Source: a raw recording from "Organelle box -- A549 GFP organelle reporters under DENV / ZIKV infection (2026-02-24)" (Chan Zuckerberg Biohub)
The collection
Live A549 human lung adenocarcinoma cells, each well carrying one GFP-tagged organelle marker, were imaged in 3D every 6 hours under four conditions: two uninfected replicate wells, Dengue virus and Zika virus. It allows organelles and cell shape to be compared with and without infection. Nobody chose this field for what it shows, and it may be uneventful.

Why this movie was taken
It is one uninfected control field, from well A6; other fields with this marker come from A6, B6 (uninfected), C6 (Dengue) and D6 (Zika). Left panel: GFP-tagged PEX3, a peroxisome marker, as a spinning-disk confocal maximum projection that may not span the cells' whole depth (gamma 0.7; brightest parts can saturate). Right panel: label-free phase of the same field, one plane, reconstructed from brightfield. Scale 0.352 µm per pixel. There are only 4 frames, at 0, 6, 12 and 18 h after the first; cells can move, divide or detach unseen between them. Contrast is fixed; bleaching, drift and focus are not corrected. There is no nuclear, membrane or infection channel.

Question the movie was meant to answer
Without virus, how do the distribution and brightness of the PEX3 signal, and the number and shape of the cells, compare across 18 h?

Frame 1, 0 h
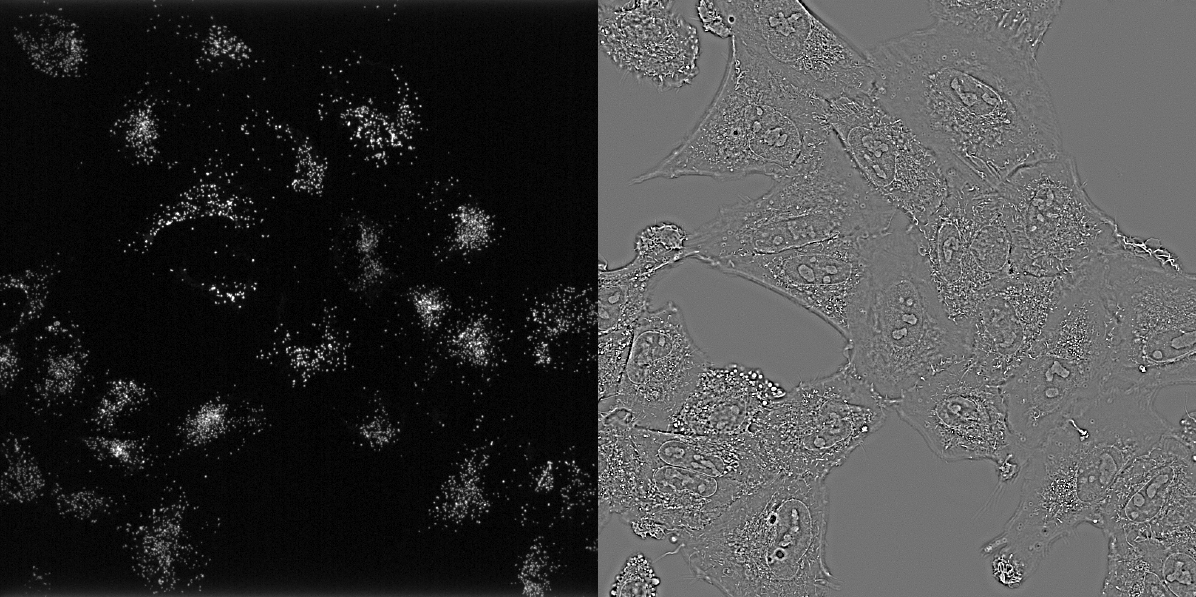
These A549 cells, a line derived from human lung adenocarcinoma, carry their peroxisomes as separate small organelles, each marked by GFP-PEX3. PEX3 sits in the peroxisomal membrane, where it docks PEX19 carrying newly made membrane proteins, so each spot reports a peroxisome or a tight group of them. Peroxisomes shorten very-long-chain fatty acids, begin ether-lipid synthesis and break down hydrogen peroxide. They also host the antiviral adaptor MAVS, and in other work flavivirus infection depleted them [PMC8874546]. This uninfected well shows how much the peroxisome population and the cells vary without virus.

At the start, about thirty cells, counting those cut by the field edge, form a patchy, subconfluent sheet that leaves roughly a quarter of the substrate open. Most are flat and well spread, with clear nuclei and prominent nucleoli, joined to neighbours but bordering open substrate; a few are compact, granular or rounded, and could be poorly attached, stressed or preparing to divide. PEX3 spots gather around nuclei and thin out toward the periphery, probably because peroxisomes are held along microtubules near the cell centre. In some cells they curve around one side of the nucleus. Neighbours already differ, some holding dense clouds of fine spots and others fewer, brighter ones. Near the centre, two dim clouds nearly touch between two side-by-side nuclei, as in recent sisters or a binucleate cell. Cell thickness, expression level and peroxisome number could each contribute to these differences.

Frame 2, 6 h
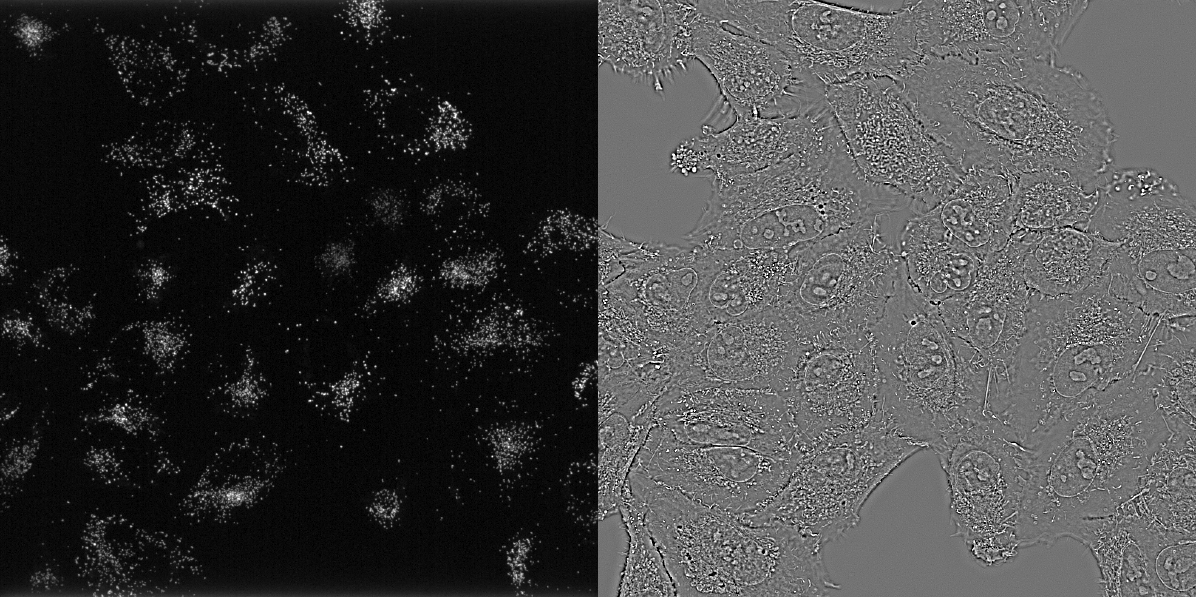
The cells have spread and packed together into a more continuous sheet. Cells now occupy the open substrate that lay left of centre, and the gap at the bottom has narrowed, so open substrate falls by about half, to some 13% of the field. The count rises only modestly, to about thirty-five, so spreading probably covers much of the newly occupied ground. Division could contribute, as could cells migrating in from outside the field, but no mitosis is caught. Some of the compact granular cells seen at the edges are gone from those places, and flat cells now lie there; reattachment and spreading is plausible, though identities cannot be followed over 6 h. Conversely, a cell in the upper centre, probably one that was flat with a clear nucleus, is now angular and granular with no clear nuclear outline.

Peroxisomes remain separate spots gathered near nuclei, with no general loss of PEX3 signal: more spots are detected than at 0 h, but the brightest are slightly dimmer. Their clouds do rearrange: in the large, spread cell at the upper right, most now sit to one side of the nucleus rather than below it, probably as the microtubule array reorients. Differences between cells persist: two dim clouds, about 10 µm apart before, are now about 25 µm apart, each beside its own nucleus, as expected if sister cells are separating. A likely matching cell near the former gap still has few, coarse spots. That favours a lasting cell-level difference in expression or peroxisome content.

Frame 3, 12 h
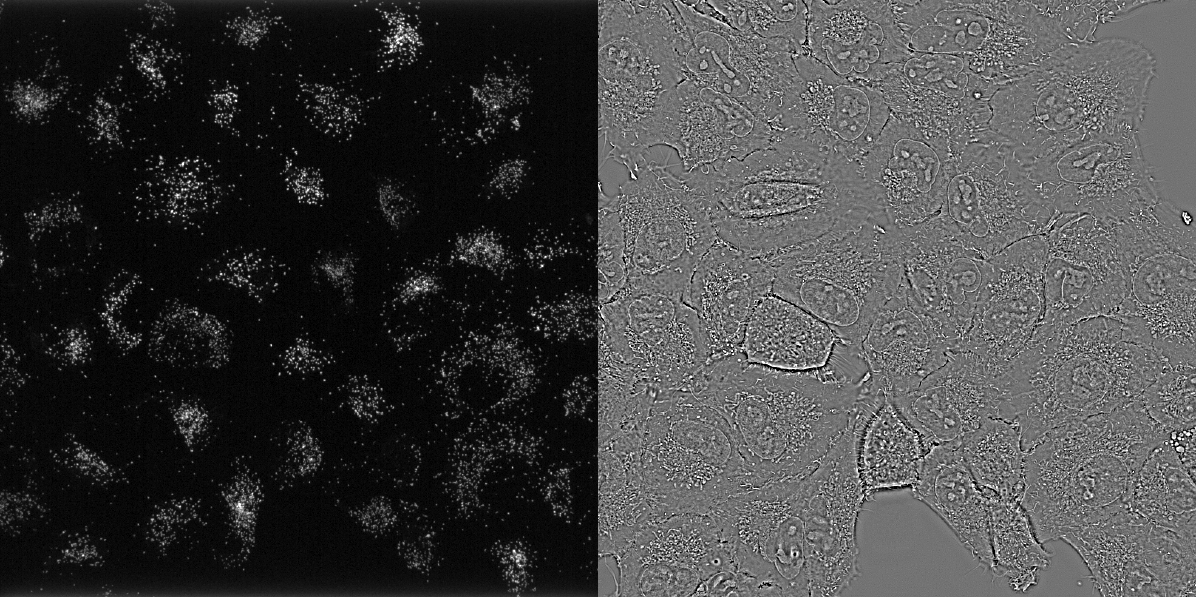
The cells continue to fill open substrate, and the sheet is now nearly confluent, with about 5% of the field still open. The upper-left gap has almost closed, broad flat edges reach into the upper-right space, and the lower gap is smaller. The count has risen to about forty-five, so division and inward migration probably both contribute, though no mitosis is caught. Two cells, one left of centre and one bordering the lower gap, are now compact, granular and sharply bordered. Each keeps PEX3 spots, so they have contracted without losing their peroxisomes: in the first the spots encircle a sparse centre, in the second they gather toward one side. Early mitotic rounding, recent division or local detachment could explain them. Above them, a broad flat cell has a thickened, spindle-shaped centre bordered by sharp ridges. It is probably the cell with a long nucleus seen there before, whose peroxisomes now scatter across the centre instead of arching along one side. A raised or folded nuclear region, or a narrow cell lying on top, could produce this.

Peroxisomes remain numerous and discrete. In two large cells at the right, they now spread broadly around the nuclei, as a ring in one and a looser horseshoe in the other, where clouds in that area were more one-sided at 6 h; spreading, microtubule rearrangement or preparation for division could redistribute them. The two dim clouds persist as fine spots in nearly the same places, strengthening the case for stable cell-to-cell differences in PEX3 level or peroxisome content.

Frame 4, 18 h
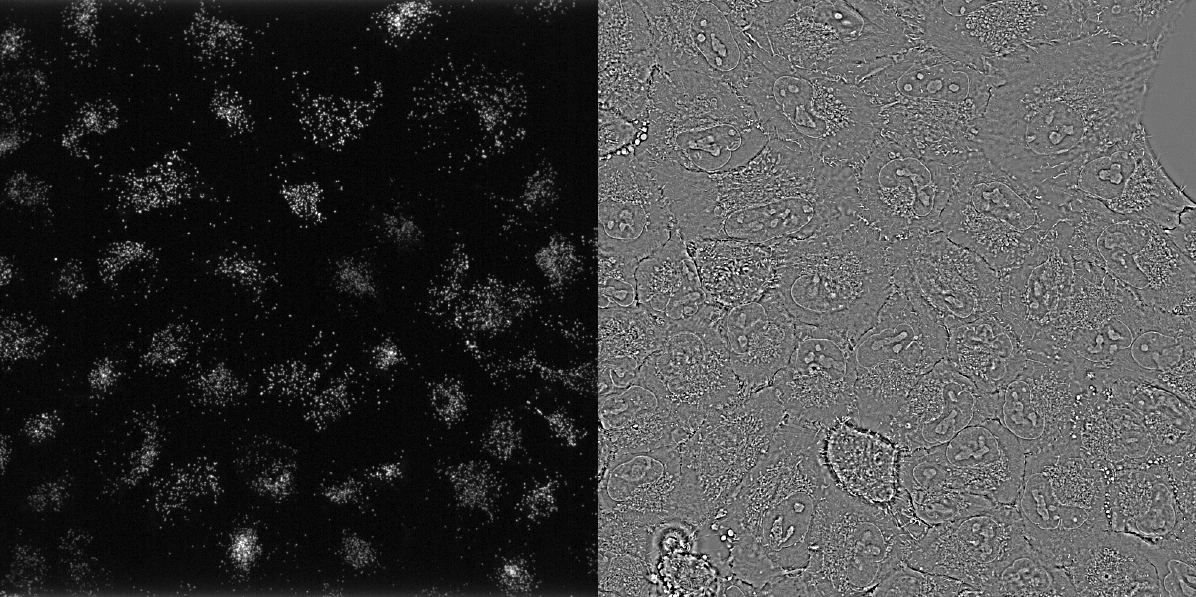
The sheet has become almost confluent: cells now cover the lower gap, leaving mainly the upper-right space, under 2% of the field, and the count is about fifty. On the right, smaller cells with compact PEX3 clouds now occupy the area where two large cells carried broad perinuclear clouds. Left of centre, two flat cells with similar fine clouds lie where one compact cell stood. Both changes fit divisions between frames, but displacement by neighbours could also explain them, and no mitosis is caught. Two closely paired clouds near the centre probably belong to two cells already side by side at 12 h, whose peroxisomes have drawn together as the cells crowd.

Peroxisomes still follow cell shape. In the broad upper-right cell they spread more widely, while in crowded cells they stay close to the nucleus. One compact, granular cell with PEX3 spots remains in the lower centre, close to the earlier one. If it is the same cell, 6 h of contraction would argue against ordinary mitosis. A second granular cell, left of centre, also keeps its peroxisomes. The flat cell above it again shows a single long nucleus with peroxisomes arched along one side, so its spindle-shaped thickening was probably temporary. At the lower left, a rounded, bleb-like cell or clump lies over only faint PEX3 spots, probably dying or detaching, though its peroxisomes may lie outside the imaged depth.

The two dim clouds persist. Over 18 h, this uninfected field shows growing cell density and peroxisome rearrangement without general PEX3 loss: detected spots rise by about 30%, less than the cell count, so cell density must be considered when comparing infected wells.

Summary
Peroxisomes handle very-long-chain fatty acids, ether-lipid synthesis and hydrogen peroxide, and PEX3 in their membrane helps import new membrane proteins. In this uninfected field, the peroxisomes stay discrete while the cells around them crowd together. At 0 h, about thirty A549 cells form a patchy sheet, with peroxisomes gathered near nuclei, probably along microtubules. By 6 h about thirty-five cells occupy much of the open substrate, and peroxisome clouds have shifted around some nuclei. By 12 h about forty-five cells leave only small gaps; two large cells have broad perinuclear peroxisome clouds, and two compact, granular cells keep their peroxisomes. By 18 h about fifty cells form an almost confluent sheet, with smaller cells where the two large ones lay. Peroxisomes spread widely in the broad upper-right cell and stay close to nuclei in crowded neighbours. One rounded, bleb-like cell or clump at the lower left is probably dying or detaching. Division and migration probably both raise the count, though no mitosis is caught.

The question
Partly answered. All four frames show PEX3 as separate, mainly perinuclear spots, with cloud shape changing as cells spread or crowd. There is no general loss: detected spots rise from about 1,800 to 2,300 and total signal by about a fifth. Cells increase more, by roughly 60%, so spots per cell fall by perhaps a fifth, as might follow if dividing cells share their peroxisomes, though crowding also hides spots. Median spot brightness drops by about 9% and the bright tail by about 14%, mostly in the first 6 h. Another field of this well dims similarly, while two in the replicate well change by only about 3%. Bleaching, focus, limited depth and changing cell composition prevent attributing the dimming to PEX3 itself. Open substrate falls from about 24% to 13, 5 and under 2%, and loosely spread cells with open edges give way to smaller, packed polygonal cells. The three other uninfected fields examined also fill in and gain spots. One field cannot establish the uninfected range or any difference from infected wells.

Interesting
1. Two adjacent cells keep dim, fine PEX3 clouds in all four frames. At 0 h the clouds lie about 10 µm apart between two side-by-side nuclei; from 6 h they are 23–30 µm apart. They could be sisters sharing low reporter expression or low peroxisome content. Persistence is fairly certain, kinship a guess. Frequent imaging with lineage tracking, then staining for endogenous PEX3, PMP70 and catalase, would separate these.

2. Compact, granular cells keep their peroxisomes, and no nucleus is clear in phase. In one at 12 h the spots encircle a sparse centre, and two flat cells lie there at 18 h, which fits division. Another persists near the same place from 12 to 18 h, too long for ordinary mitosis if it is one cell, so retraction under crowding or stress is possible. Confidence is low: their angular outlines do not settle it. A DNA marker, a caspase reporter and ten-minute imaging would.

3. Peroxisome clouds spread in broad cells and tighten in crowded ones, so cell area may set their reach through microtubules, along which mammalian peroxisomes move [PMC5888202]. Confidence is low to moderate for the pattern, which rests on a few cells, and low for the mechanism. Micropatterned cells of fixed area, with and without nocodazole, would test it. This matters because infection could alter density and mimic a peroxisome effect.

